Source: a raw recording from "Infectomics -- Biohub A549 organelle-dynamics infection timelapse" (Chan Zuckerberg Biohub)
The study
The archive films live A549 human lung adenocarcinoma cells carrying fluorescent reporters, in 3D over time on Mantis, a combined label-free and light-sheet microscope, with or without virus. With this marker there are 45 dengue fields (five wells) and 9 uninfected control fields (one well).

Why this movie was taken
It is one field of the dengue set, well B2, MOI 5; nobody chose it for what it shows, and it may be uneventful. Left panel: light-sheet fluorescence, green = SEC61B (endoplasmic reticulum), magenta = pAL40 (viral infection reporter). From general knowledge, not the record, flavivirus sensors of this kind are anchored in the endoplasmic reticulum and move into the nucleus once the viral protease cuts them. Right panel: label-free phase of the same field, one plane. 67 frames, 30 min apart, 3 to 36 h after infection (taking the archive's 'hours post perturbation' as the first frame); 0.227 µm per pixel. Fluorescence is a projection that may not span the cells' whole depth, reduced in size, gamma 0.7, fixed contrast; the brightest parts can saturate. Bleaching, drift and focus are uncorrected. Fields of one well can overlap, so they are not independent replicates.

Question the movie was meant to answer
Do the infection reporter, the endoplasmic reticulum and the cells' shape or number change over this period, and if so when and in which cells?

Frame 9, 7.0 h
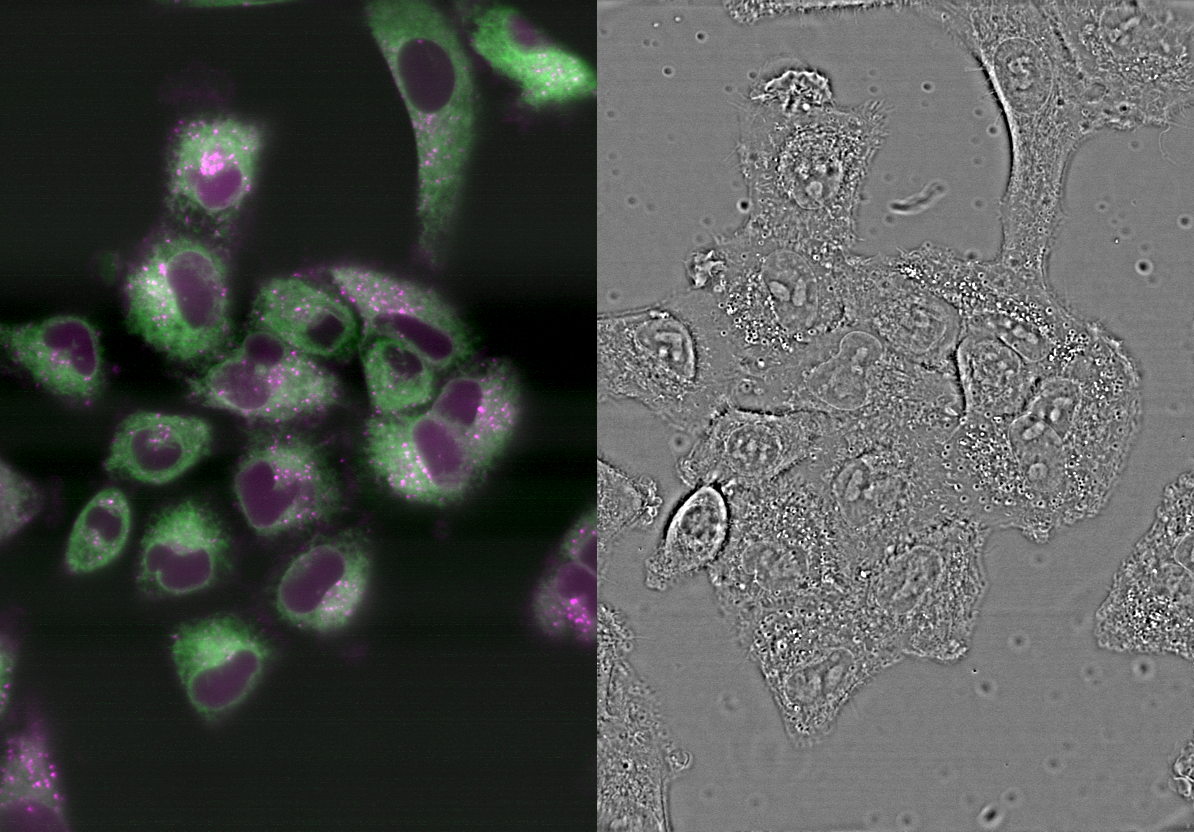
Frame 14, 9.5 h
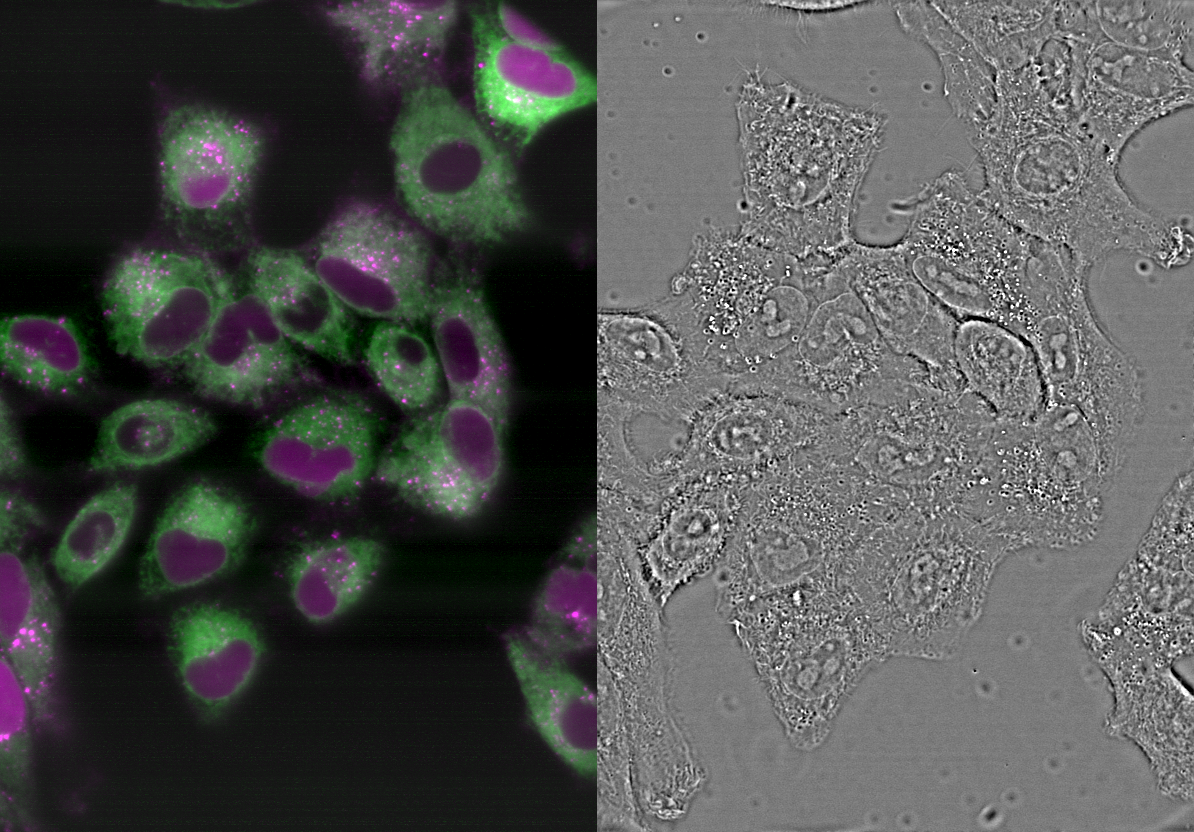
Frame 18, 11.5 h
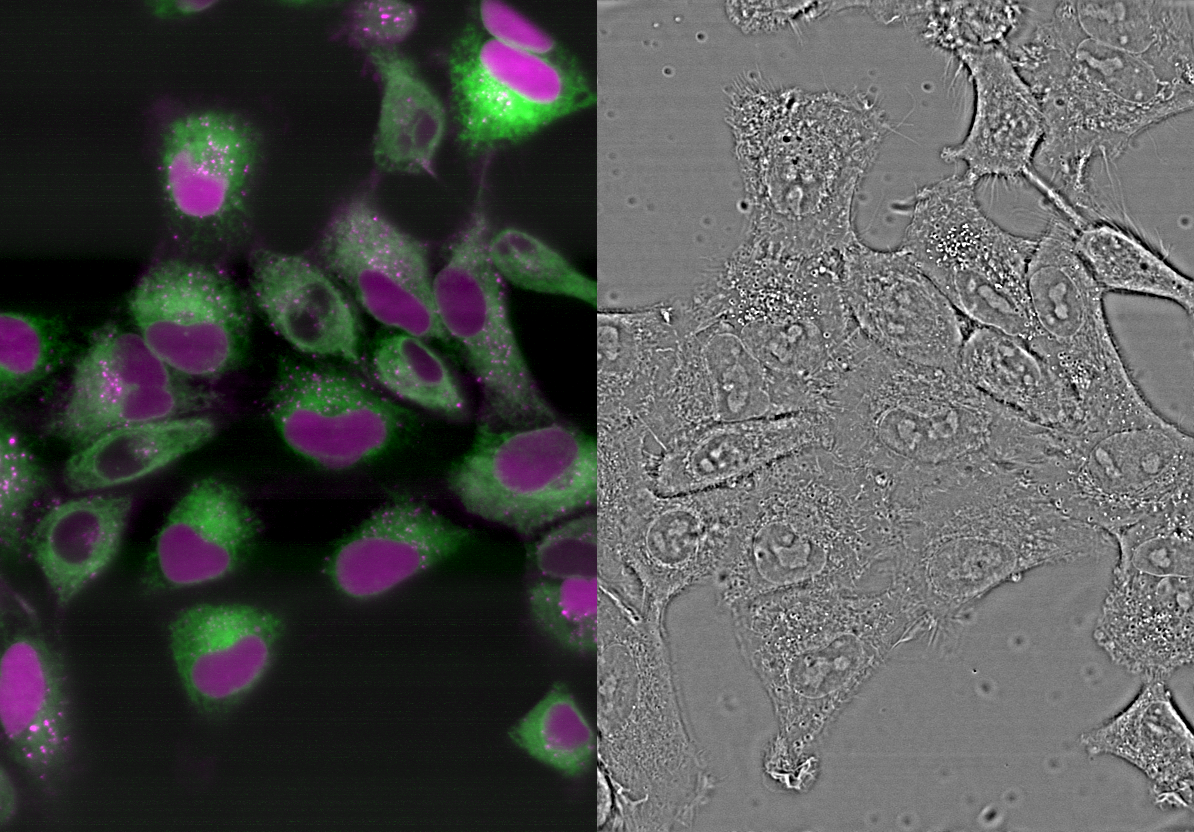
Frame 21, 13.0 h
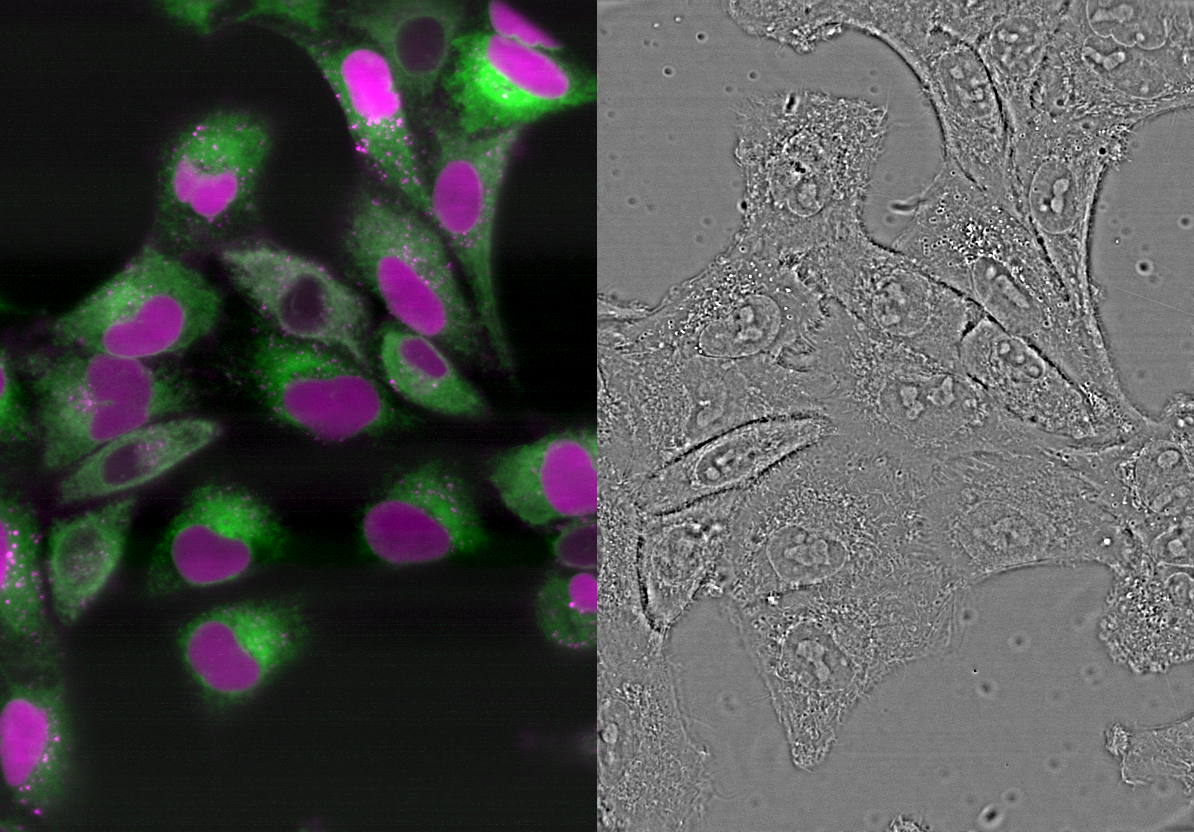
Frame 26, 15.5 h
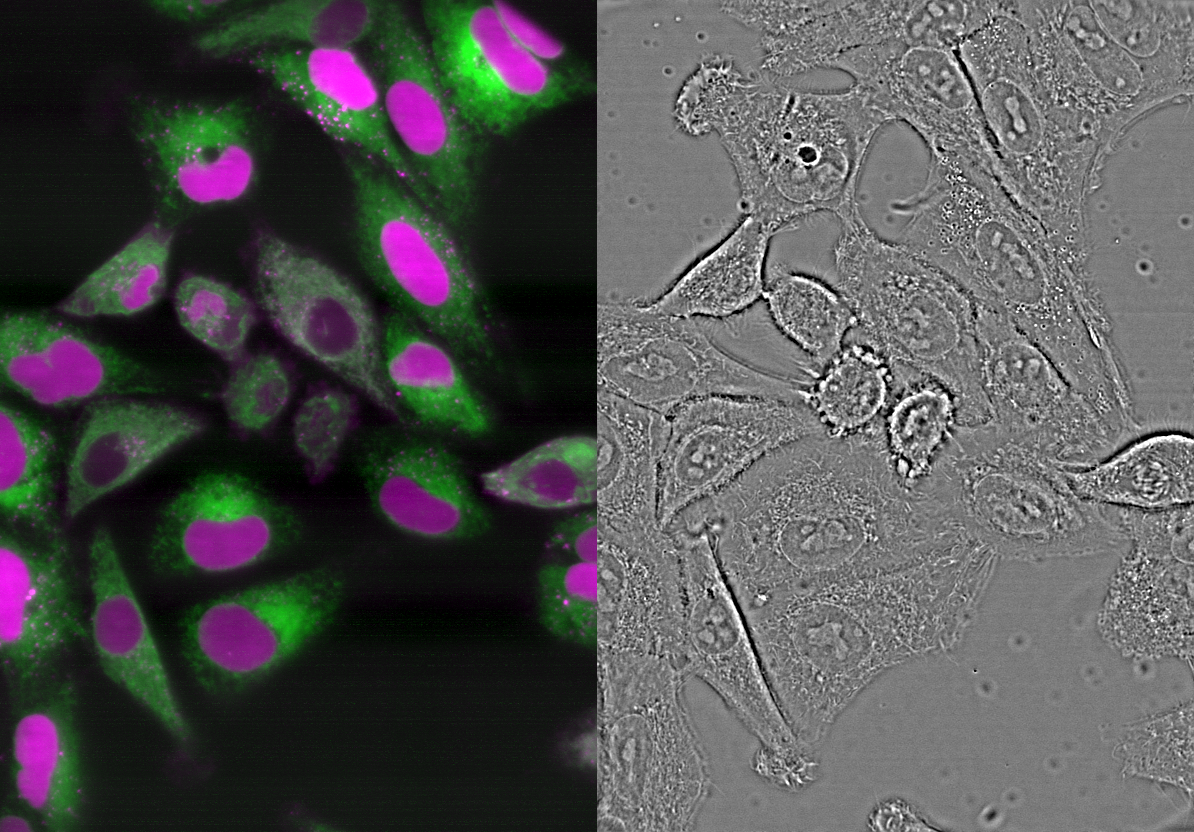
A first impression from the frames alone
Sisters born at 3.5 h release their sensor hours apart. Seen: both daughters can be followed frame to frame and both nuclei are dim at 9.5 h. The smaller sister gains nuclear pAL40 at about 13-15.5 h and its cytoplasm becomes SEC61B-dominated. The other keeps an almost empty nucleus and mixed cytoplasm until about 17 h and completes its shift near 22 h. Established: sisters start with similar reporter expression and cell-cycle age. Inference: this makes expression level or division timing poor explanations for the delay. It points to infection after division, unequal sharing of a few incoming genomes, or random delay in starting viral translation. It also contrasts with the summary's remark that sisters often match; those matched pairs were born after release.

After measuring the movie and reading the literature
Sister cells switch on dengue sensor hours apart
Two cells born from one division about 3.5 hours into a dengue infection showed the virus-protease signal about four hours apart although they started with similar amounts of sensor; such a gap of three hours or more was seen in 3 of 11 early-born sister pairs, while 8 of 11 differed by less than two hours.

What is not tested comes first. The cause needs genome counts, a short virus pulse and lineages from all 45 fields; none could be run here. The one test of sisters against random cells of the same field was negative.

Dengue's protease frees an ER-anchored sensor, which then collects in the nucleus; nuclear brightness therefore marks active viral protease (principle in PMC9640912; that pAL40 is such a sensor is general knowledge).

The observation holds. A flat cell at 3.0 h is two rounded daughters at 3.5 h, and both can be followed in every frame to 24.5 h. Their nuclei are similarly dim before 10 h. The small sister crosses 0.2 at 12.4 h and the large one at 16.7 h; from 0.12 to 0.5 the lag is 3.3-4.4 h. Integrated nuclear signal is shifted by about 4 h. Early cytoplasmic sensor is 0.15 and 0.17, so supply is a poor explanation, although the late sister ends somewhat higher. One detail is wrong: the late sister begins to rise at 14-15 h, not 17 h. Its cytoplasmic change could not be measured.

A gap of 3 h or more was seen in 3 of 11 early-born pairs. The second, in the same field, differs by 3.0-5.1 h; the third, in well A3, by 12-14 h, but its signal is faint. One B3 pair differs by about 2 h. The other seven, in four fields of four other wells, differ by 0.2-1.5 h where both cross; in one of these a sister never makes the larger rise. Unrelated cells of a field differ by a median of about 2 h, and 25-29% by at least 3.5 h. Sisters are neither demonstrably more nor less alike than that (p = 0.15-0.39). One uninfected field shows no nuclear accumulation.

The interpretation is partly supported. Shared birth time and similar sensor did not fix onset in this lineage. The claim that pairs born before release disagree fails as a rule: 8 of 11 agree within 2 h. Pairs born after release were not measured. The four pairs with the latest start have the four largest gaps, which would fit few genomes starting independently, as shown for HIV. That was seen after the fact. Uneven sharing, entry after division, intrinsic delay and host-state differences remain open, as does second-round infection in the A3 pair.

Projection and uncorrected illumination could move small or faint lags, but are unlikely to make a parallel 4 h shift. Variable onset between cells is known; what is left as new is its measurement in a few dengue sister pairs, within a limited search.

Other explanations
1) Tracking swap in A/B: about 3%; every frame followed. For C/D, P1, P3, P5, P7 and P10 identity is less strict (frames skipped, automatic tracking).
2) Different sensor amount, nuclear size or depth: about 10%; the integrated signal and own-baseline thresholds give the same lag, but depth is uncorrected.
3) Different host state of the daughters (size; A divides again at 24.5-25.5 h, B not by 26.5 h): about 25%, untested.
4) Late daughter infected by progeny virus: about 5% for A (onset 14-15 h; from general knowledge of the dengue cycle), more open for P6b (onset about 26 h).
5) Sensor drift or mitotic mixing without infection: unlikely. Nuclear-like pAL40 covers 4-10% of area in 5 dengue fields at 24.5 h and 0.00% in 1 control field.
6) First reader's contrast, that pairs born after release match and pairs born before do not: only its first-born half was counted, and 8 of 11 early-born pairs have lags below 2 h. Later-born pairs were not measured.
Projection and excerpting: out-of-focus cytoplasm over a nucleus raises its baseline, black-point clipping and horizontal illumination stripes affect faint values, and no correction was made. This can shift small lags and the faint pairs (P6, C/D), but is unlikely to make a parallel 4 h shift in a more than tenfold rise. Values in A and B stay below saturation (maximum 0.78 and about 0.89). No temporal averaging is described.

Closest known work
Nearest opened, PMC9640912 (passages): same sensor principle in live dengue-infected cells, translocation from about 8 h; no sister comparison in the passages read. Left as new: the measured onset gap between dengue sisters, in 3 of 11 pairs.
PMC5094736 (passages): HIV onset set by the first virus to fire; higher multiplicity gives earlier onset (34.5 to 22.6 h). Same logic, different virus, no sister pairs in the passages read.
PMC8402812 (passages): review of single-cell infection variability including dengue and variable adenovirus onset; no sister-cell passage found.
Not opened, openings only: PMC5671993 (HSV-1 onset varies by more than 3 h between cells); PMC8100109 (single-cell poliovirus kinetics); PMC6146703 (adenovirus genomes shared equally at mitosis).
Seven title and abstract searches of open papers found no onset comparison between flavivirus-infected sisters; this is a limited search.

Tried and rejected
Cytoplasmic ring measure: unusable late in A, where bright neighbours enter and the ratio rises falsely.
Tracks: P2 (B3) dropped after jumping to another cell; P5b and P8a re-seeded from frame 13; field cells that jumped were cut or omitted. Births enlarged and checked for A/B, C/D, P4, P6, P8 and P9; for P1, P3, P5, P7 and P10 they rest on overview sheets.
Control-cell tracks drifted off their cells, so the control rests on field-level area and on view.
Left-edge pair born at 3.5 h in the main movie: one daughter leaves, not used.
Against or awkward: permutation test negative at all three rises. In C/D, D crosses 0.1 at 9.0 h and its 10% level at 8.9 h before falling back, so low thresholds are unreliable there; D leaves after 17 h. P10 gives a small lag at low rises, but one sister never rises by 0.2 while the other does at 13.2 h. P6b never rises by 0.2 while P6a does at 19.4 h.

